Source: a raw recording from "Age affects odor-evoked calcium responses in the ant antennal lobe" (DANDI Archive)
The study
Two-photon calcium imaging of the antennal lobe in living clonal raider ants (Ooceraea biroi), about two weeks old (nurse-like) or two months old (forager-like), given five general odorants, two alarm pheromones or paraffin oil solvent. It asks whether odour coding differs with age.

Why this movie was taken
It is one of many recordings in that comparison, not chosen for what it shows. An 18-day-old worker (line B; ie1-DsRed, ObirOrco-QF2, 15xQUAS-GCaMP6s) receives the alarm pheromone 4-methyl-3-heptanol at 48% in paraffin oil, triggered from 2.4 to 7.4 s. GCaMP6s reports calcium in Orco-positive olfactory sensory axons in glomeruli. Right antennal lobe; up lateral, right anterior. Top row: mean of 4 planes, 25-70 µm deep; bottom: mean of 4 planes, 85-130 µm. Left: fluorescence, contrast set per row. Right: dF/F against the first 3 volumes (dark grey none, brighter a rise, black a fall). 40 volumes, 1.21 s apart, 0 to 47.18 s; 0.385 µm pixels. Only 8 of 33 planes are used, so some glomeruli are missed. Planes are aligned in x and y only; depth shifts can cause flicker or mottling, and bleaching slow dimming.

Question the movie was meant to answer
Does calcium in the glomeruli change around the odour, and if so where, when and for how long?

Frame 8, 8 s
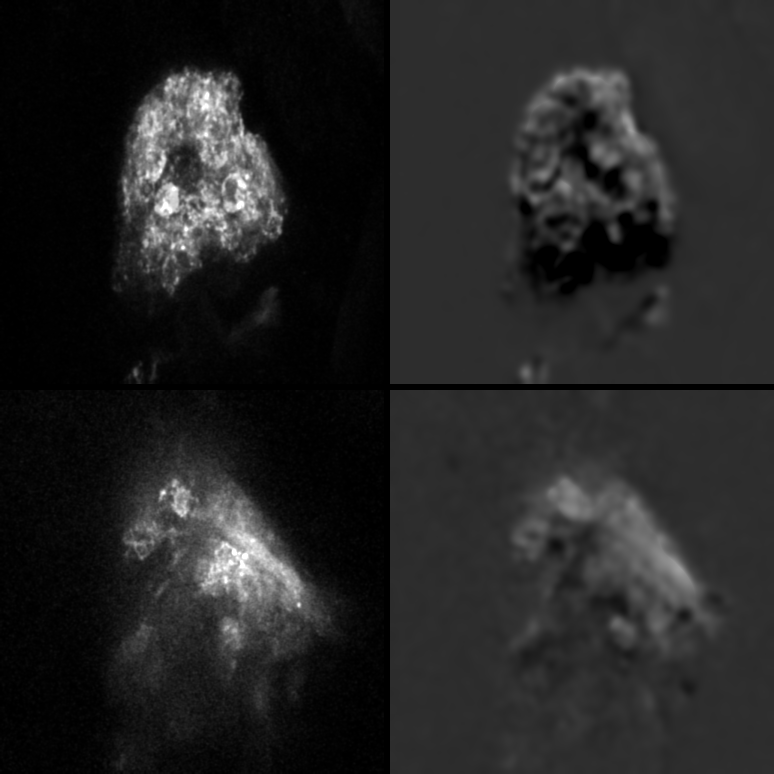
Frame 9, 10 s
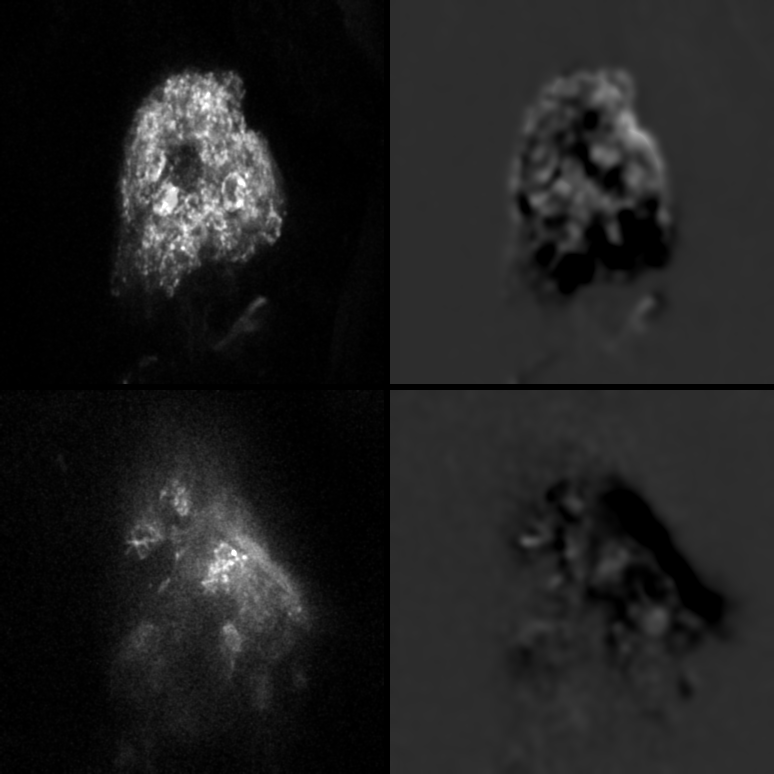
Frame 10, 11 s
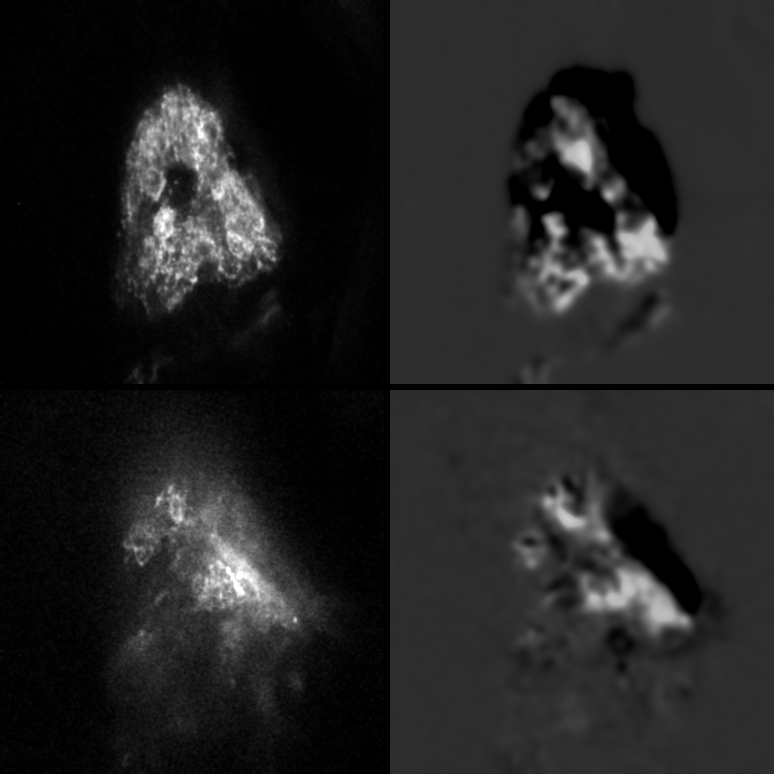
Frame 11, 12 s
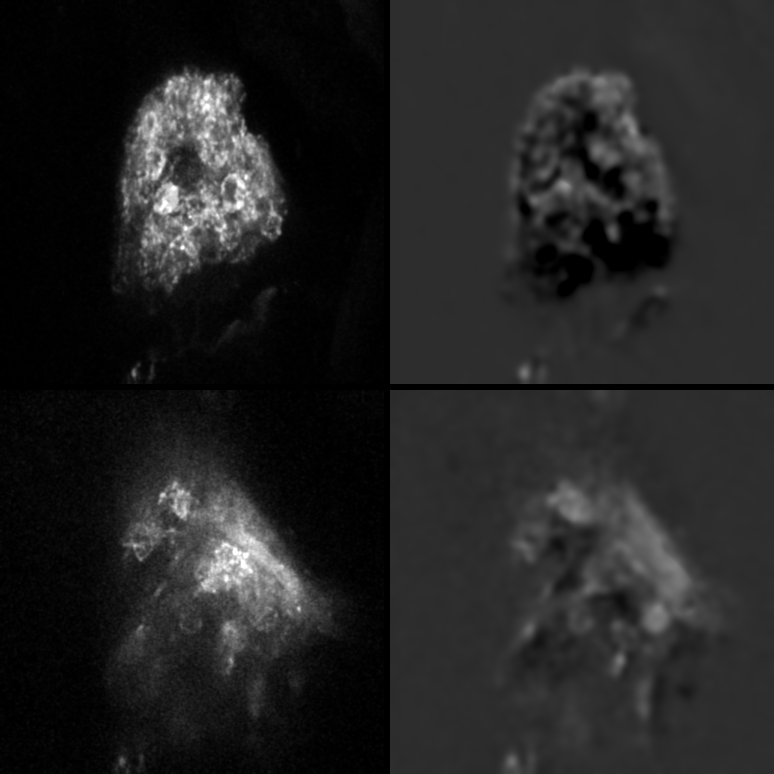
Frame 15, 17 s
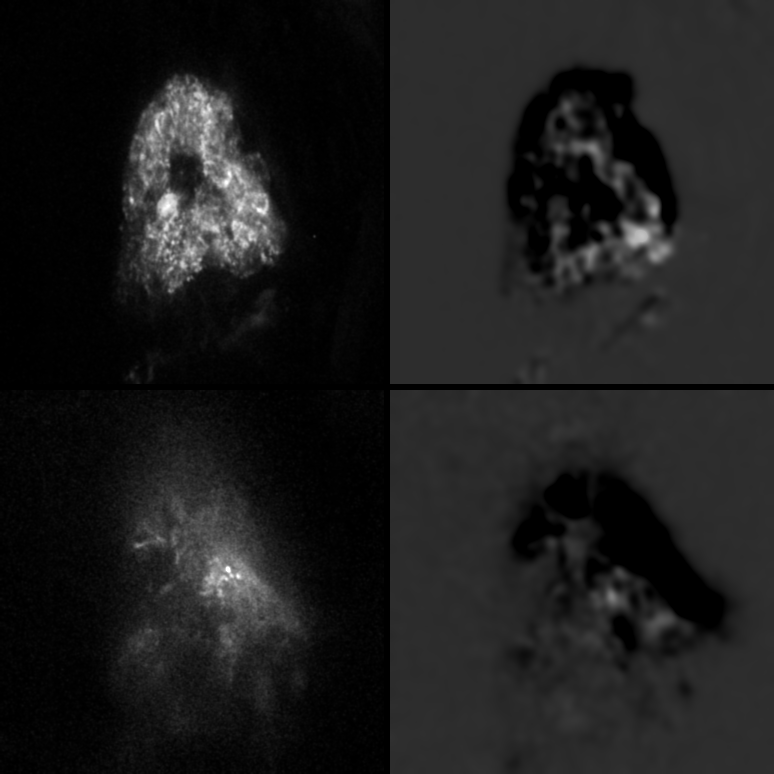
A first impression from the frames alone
One deep glomerulus brightens at about valve closure and stays bright for more than 15 s. Seen in frames: the site is indistinct through 6 s, raised at 8 s, clear at 12, 13, 18 and 19 s, and weaker from about 22 to 31 s. It remains positive at 10 and 13 s when the fibre band beside it falls, which a shared position change does not explain easily. My notes put the local contrast gain at 30 to 40% from 12 to 19 s and report a rise in the same place in another trial with this pheromone. Established: GCaMP6s decays over a second or more, and alarm pheromones activate few glomeruli in this species. Inference: calcium, odour at the antenna or firing outlasts the 5 s pulse. The late onset and long tail are the unexplained parts.

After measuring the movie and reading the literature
Alarm-scent glomerulus stays bright after the pulse
In one ant's smell centre, a small deep glomerulus (a cluster of smell-nerve endings) brightens about five seconds after the alarm-scent valve is triggered and fades over roughly 20 seconds; all five trials opened with this scent contain a deep spot that behaves similarly, so it is probably the ordinary response, but why it outlasts the pulse was not tested.

Not testable here, and needed for any claim about cause: odour at the antenna, other pulse lengths, solvent trials, and the glomerulus followed through all 33 planes. One test also came out partly against the reading: local contrast, the reader's measure, is not specific to this pheromone. The propionic acid movie of the same ant has a spot elsewhere with +59% contrast and a similar slow course.

What is seen holds. A small round glomerulus deep in the lobe rises in contrast from about 0.7-0.8 to 1.17 at 10.9 s, stays above 1 to about 19 s, and returns close to baseline by 45 s. The recording jerks repeatedly, so I compared each frame with the early frame most like it. The gain remains: +47% in contrast, +56% in absolute fluorescence. It shrinks, but stays positive, in the worst jerks.

Using absolute gain above 50% after matching, a search of the whole deep panel finds a spot in 5 of 5 heptanol trials from four ants, and in 0 of 1 propionic acid trials; this site itself shows -16% with propionic acid. In the same ant's other heptanol trial the strongest spot lands within about 3 um after registration. I did not establish that the other ants' spots are the same glomerulus. Tail length varies: one trial is still 48% up at the end, another is back to baseline by about 30 s. A paired neighbour that rises in the repeat trial does not gain contrast here.

The panel averages four planes 15 um apart with no depth correction. Motion between planes could create or alter a gain, so the size is uncertain; repeated location, matching and absence with propionic acid make it an unlikely sole cause.

The late onset needs no new biology. The Methods give a 3 s delay, a 5 s pulse, baseline in frames 1-5 and peak in frames 9-14. Nor is it tied to valve closing: two spots in the repeat trial rise by 6 s.

The long tail is real in this movie, but its cause is inferred. GCaMP6s decay alone (established: one to a few seconds) is too fast. Lingering odour is my first choice, then prolonged receptor activity, then slow calcium clearance. Flies already show calcium outlasting measured pulses and firing for minutes in some receptor-odour pairs.

The nearest paper is the source itself, whose caption indicates plotted time courses for six alarm-responsive glomeruli; I could not see the figure. It is an expected response with one open question about duration.

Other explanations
1. Depth shift brings the spot into focus. For: repeated jerks, whole-lobe drift, contrast false positives in other movies, a motion-like spot with the same course in propionic acid. Against: gain remains at matched frames (+47% contrast, +56% absolute, median r 0.987), and absolute gain above +50% occurs only with heptanol (5 of 5 against 0 of 1). About 8%.
2. Bleaching of the surround. Against: the disc itself rises to about 2x at 10.9 s, then falls. About 1%.
3. Spontaneous activity. Against: similar onset in 5 of 5 heptanol trials. About 2%.
4. Air switching or solvent. Against: no gain at this site with propionic acid, one trial only; solvent untested. About 4%.
5. An off response to valve closing. Against: two spots in rec_16045120 already rise at 6.0 s, before closing at 7.4 s or about 8 s. For: onset near closing in the main movie. About 5% (this would still be an odour response).

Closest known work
Nearest: PMC11265976 (opened). Same species, sensor, odour and recordings; alarm glomeruli with time series plotted. Left as new: only an explicit description of the slow course for this odour in five trials, with its cause unknown.
PMC5960692 (opened at passages): Drosophila receptor axons show prolonged calcium outlasting a 10 s odour, pulses checked by photoionisation detector; different species and odours, stimulus measured.
PMC4735300 (opened at passages): some odorants keep a Drosophila larval receptor neuron firing for minutes after 0.5 s; spikes, receptor- and odour-specific.
PMC9925048 (opened at passages): locust receptor neurons show delayed and offset motifs; spikes, 1-4 s pulses.
Hart et al. 2023, earlier ant study: tried PMC10334690 (id from memory), not in the open collection, not read.
PMC13733831 (short text only): developing ants; no match.

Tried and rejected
Automatic peak placement moved the disc to the band edge (268,220), with a noisy trace and no onset. The same coordinates in rec_16045120 show a falling ratio; the lobe there is displaced about 16 px and 24 px, corrected by registration. My first choice of spots in the other movies used the 8-20 s dF/F maps and so favoured slow responses; the blind frame-matched search still selects frames 10-20 but tests the propionic acid movie and late frames in the same way. Contrast as a specificity measure was dropped after it also found spots in propionic acid. rec_16035715 has the shortest tail: 1.52 at 11-15 s, 1.21 at 19-23 s, 0.95 by 29-36 s.
Processing: the panel is a mean of four planes 15 um apart, aligned only in x and y. This could create or dilute a gain if the glomerulus moved between planes, and may explain part of its size; frame matching reduces but does not remove this. Display compression was undone using the stated gamma and limits; dF/F panels were used only for locating.

